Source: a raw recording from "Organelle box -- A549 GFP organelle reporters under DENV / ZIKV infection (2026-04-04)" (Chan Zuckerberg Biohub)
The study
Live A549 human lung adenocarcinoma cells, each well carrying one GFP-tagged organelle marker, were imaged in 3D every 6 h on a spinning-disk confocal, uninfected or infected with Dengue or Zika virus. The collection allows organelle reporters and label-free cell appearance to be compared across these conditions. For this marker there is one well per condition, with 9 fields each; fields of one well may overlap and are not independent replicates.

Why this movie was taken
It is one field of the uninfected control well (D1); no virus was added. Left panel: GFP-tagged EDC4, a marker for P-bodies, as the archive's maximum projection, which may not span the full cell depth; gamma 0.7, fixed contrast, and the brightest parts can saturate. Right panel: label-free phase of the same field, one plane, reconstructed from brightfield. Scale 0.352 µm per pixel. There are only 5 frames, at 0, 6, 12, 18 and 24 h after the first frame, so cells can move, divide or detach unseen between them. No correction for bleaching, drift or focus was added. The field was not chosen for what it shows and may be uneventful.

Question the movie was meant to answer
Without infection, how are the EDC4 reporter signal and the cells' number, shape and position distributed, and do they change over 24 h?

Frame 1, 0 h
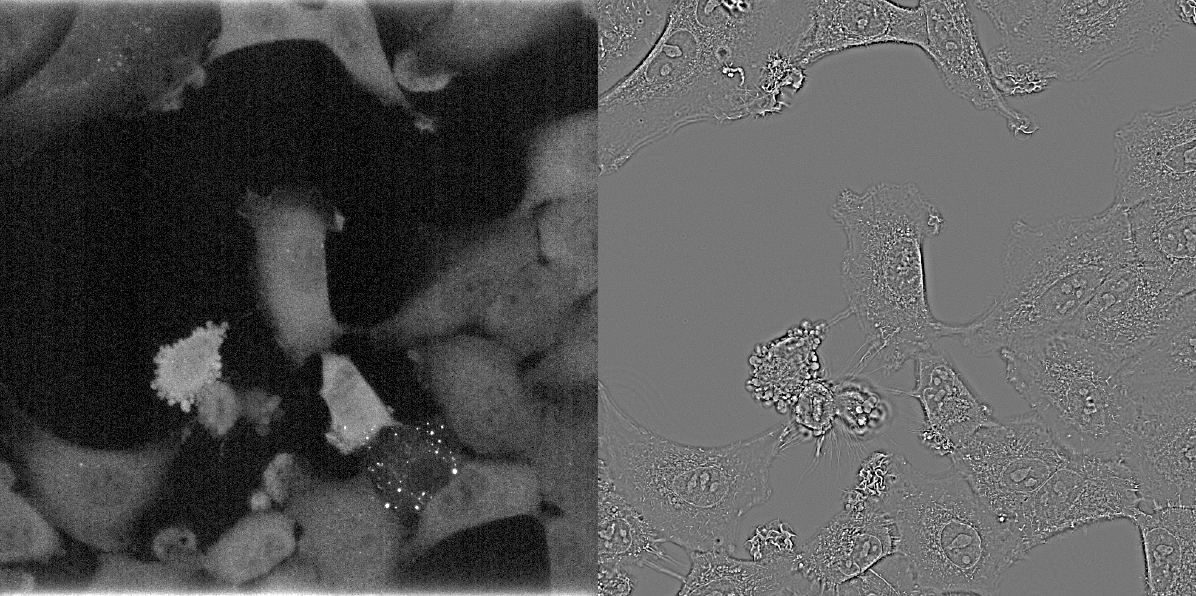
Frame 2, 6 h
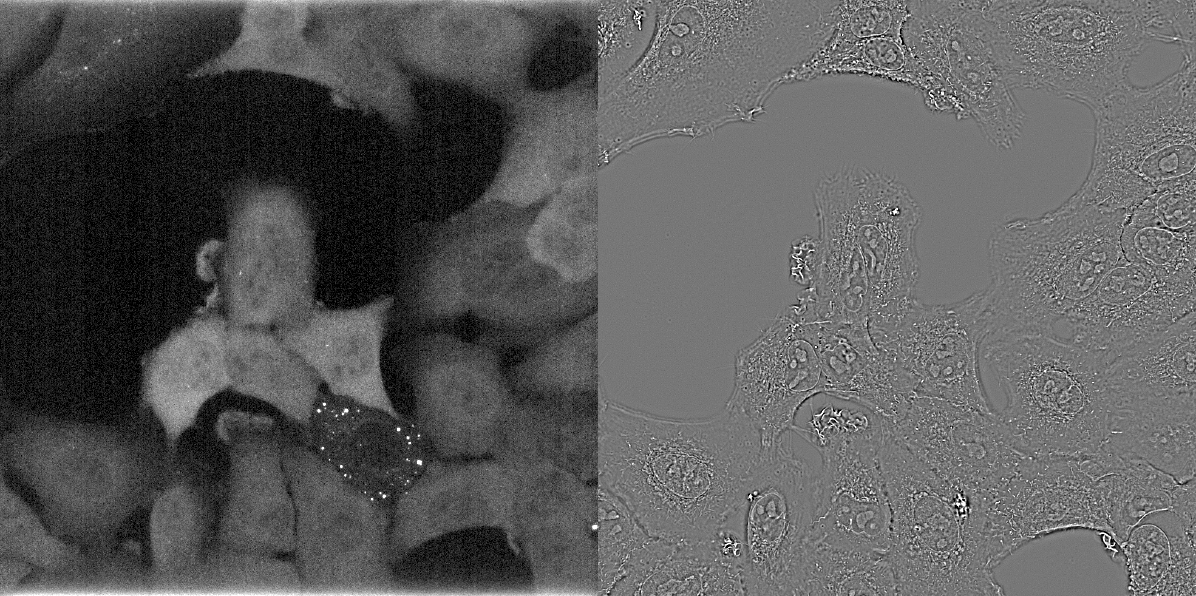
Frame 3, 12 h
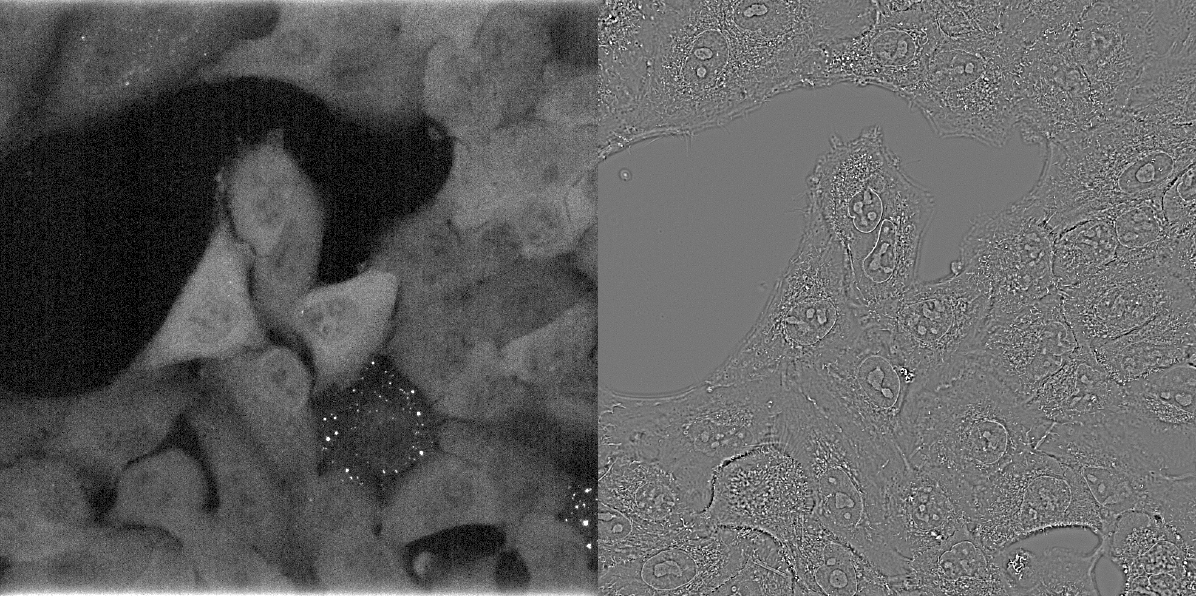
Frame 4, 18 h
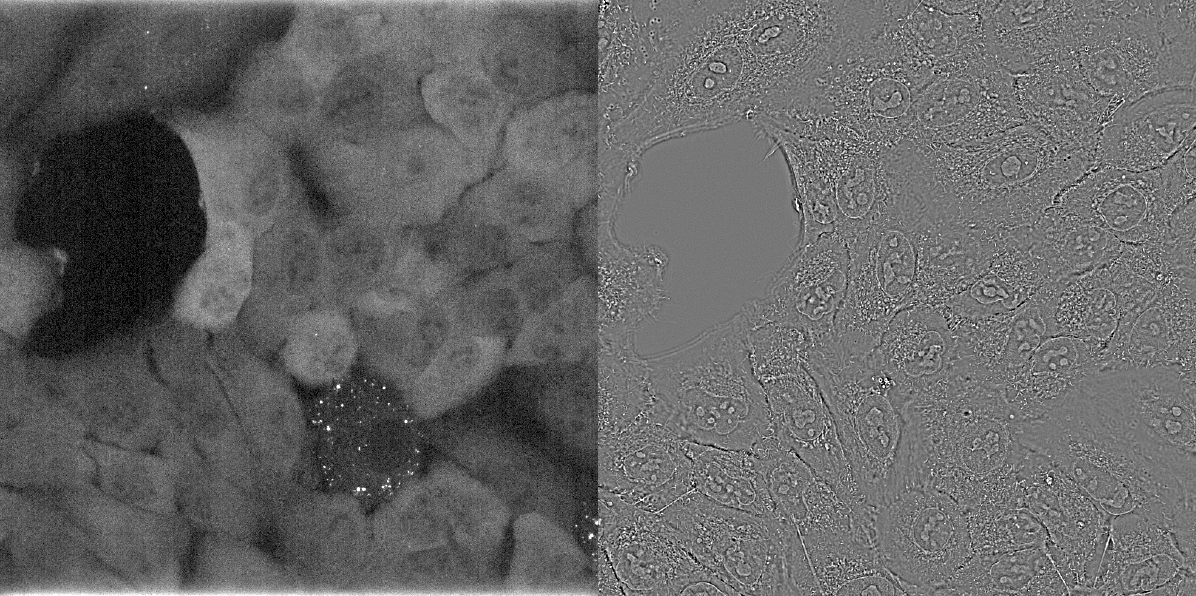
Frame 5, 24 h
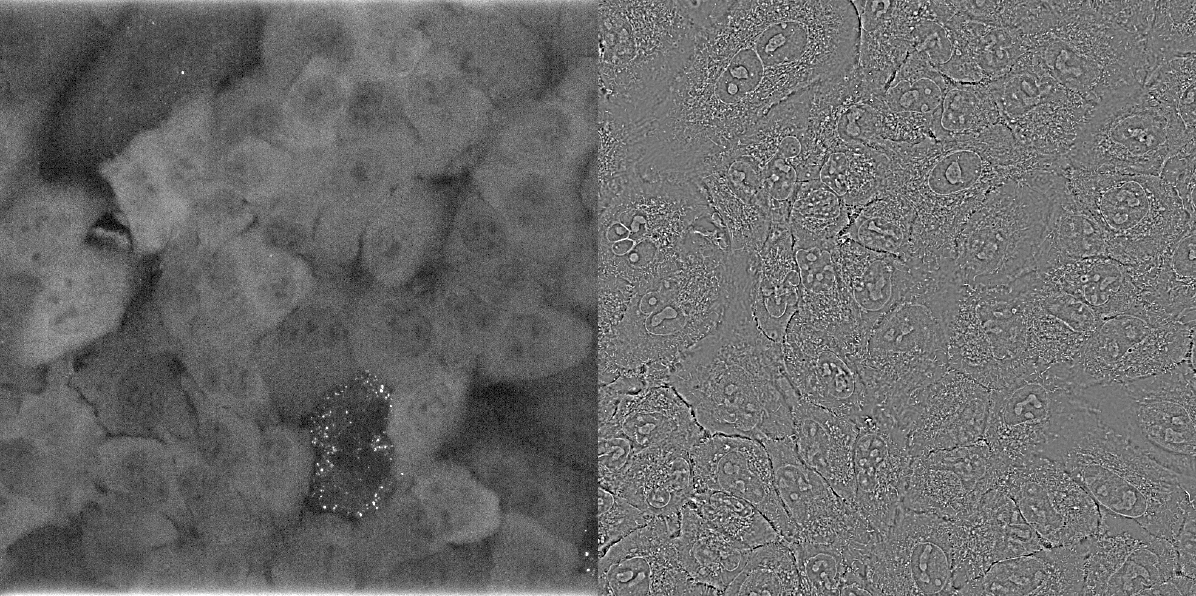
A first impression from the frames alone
Two sharply different reporter states, all-condensed or all-diffuse, with no clear intermediates for 24 h. In every frame one central cell holds many bright EDC4 foci over a cytoplasm dimmer than that of its neighbours, while touching neighbours are brighter but show none or a few foci. Uniform tagged expression with a variable stress level should give a graded range. The split looks more like two cell types or expression states. Inference: untagged or silenced cells in a mixed pool with autofluorescent haze, a mislocalised tag in most cells, or a real bistable partition of EDC4. This matters for any infected-versus-control P-body count, because a field average would be set by one or two cells.

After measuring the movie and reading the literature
One cell has many EDC4 dots, neighbours few
In this uninfected field one tracked cell keeps 24-48 bright EDC4 dots over a dim background for 24 h while most cells show an even glow with no or few dots; cells in between do exist, and the cause, perhaps a mixture of differently tagged cells, is untested.

What caused the split was not tested: that needs untagged A549, staining for EDC4 and DDX6, and genotyping of sorted cells, none available here. The first reader's claim of no intermediates came out against.

P-bodies are small cytoplasmic clusters of mRNA-decay proteins, and EDC4 is one of their scaffolds. In this uninfected field one central cell shows 24-48 bright foci in 5 of 5 frames, over haze 0.50-0.60 of its surroundings. The same outline placed elsewhere holds a median of no such foci, and the cell's own foci pasted there are recovered. Noise and haze therefore do not create the contrast. A similar-looking cell is cut by the right edge in four frames, though its measured haze is not clearly low. None was seen in five other movies.

Intermediates exist. The main movie, two of three other uninfected fields and one Zika field contain cells with 2-10 foci above the same threshold. Some have intermediate haze, some have foci as bright as many in the central cell, and low haze without foci is common. In one Zika-well cell foci fell from 10 to 4 over 24 h. The fair statement is one extreme, persistent cell at the end of a range, with a gap in foci number among the few cells measured.

Between 18 and 24 h the central cell probably divided: one nucleus became two nucleus-like areas with a junction, and the halves have equal haze and 27 and 21 foci. This is one event and mitosis was not filmed. Its nuclei are dimmer than four neighbour nuclei, and foci light is 13-23% of the missing haze. Both argue weakly against one pool moving into foci, because the maximum projection, cell thickness and saturation all affect these amounts. The nuclear glow is not decisive either: nuclear EDC4 makes dots, but turned diffuse in 59% of cells with NBDY (PMC9987799).

My best guess, at about 55%, is a mixed reporter population. Untagged neighbours, a real condensed/diffuse partition, stress or flatness, and non-P-body granules remain possible.

No paper accompanies the record, which omits construct and sorting. The nearest opened work is PMC12346671, on false-positive cells in knock-in pools; only the EDC4 example is left as new. The practical point for this movie: of all spots above d=150 in the field, a count that includes edges and debris, the central cell supplies 57-83% (20/35, 20/28, 21/32, 29/35, 32/39). P-body counts here should be made per cell.

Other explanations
1. Neighbours untagged or silenced, haze wholly autofluorescence (about 12%). For: most places lack foci. Against: the foci-rich cell is dimmer in cytoplasm and nucleus although it should have autofluorescence too; autofluorescence is usually low in the nucleus (established knowledge). Overlaps with the best explanation.
2. Real partition of one EDC4 pool, condensed or diffuse (about 10%). For: low haze with many foci; P-body assembly can be dissolved, for example by NBDY (PMC9987799). Against: foci light is 13-23% of the deficit (lower bound, saturation); nuclear haze is low too; no switch was seen in the central cell.
3. Stress, cell cycle, cell size or thickness (about 15%). For: the cell is large (740-1430 um2), looks flat, and thin cells give less haze; intermediates and changing foci fit a graded variable. Against: large upper-left cell keeps only 2-3 foci >100 for 24 h; central cell stays foci-rich through 24 h and one probable division.
4. Foci are lysosomes, lipofuscin or debris, not P-bodies (about 8%). For: no second marker; bright blobs elsewhere look like debris. Against: does not explain the dim cytoplasm. Stronger for perinuclear foci of intermediate cells.

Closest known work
Nearest opened: PMC12346671 (passages): fluorescent knock-in pools contain false-positive cells from random or out-of-frame integration. Same: a pool can mix correctly and wrongly tagged green cells. Differs: TSPAN8 T2A-GFP, no EDC4 or P-bodies. Left as new: only an uncharacterised EDC4/A549 example, with cause unproven. PMC11037917 (opened, passages): randomly integrated split-tag fragment is inconsistent between cells and can be silenced; differs: iPSCs, no foci/haze split. PMC9987799 (opened, passages): EDC4 with a nuclear signal forms nuclear dots, diffuse in 59% of cells with NBDY; differs: transient transfection, no such reporter split in the passages read. PMC11098740 (opened, passages): pooled tagging with different patterns per clone; EDC4 not found in it. PMC6828937 (abstract opening only, not opened): P-bodies oscillate in Neuro 2A cells.

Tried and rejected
Haze hiding equal foci in neighbours: rejected by the paste-in test for foci of that brightness; dimmer foci could still be hidden. A strict local-noise test undercounts the crowded cell (17-21 per disc), so fixed thresholds in outlines were used. The first disc run printed nothing and was repeated. Field-wide counts include cell edges and debris. The claim that only the foci-rich cell has low haze, and that the edge cell is measurably dim, was dropped. Whole-cell segmentation was not attempted. Infected wells served only as further examples.
Could processing make it? The maximum projection favours thick cells, so some of the haze difference, and the comparison of foci light with missing haze, may come from depth; gamma, reduction in size and saturation also affect amounts. Foci of neighbours outside the projected depth would be missed. None of these readily gives 24-48 foci in one cell and a median of 0 in control outlines for 5 frames, but the raw stacks were not available. Six-hour spacing hides the division.

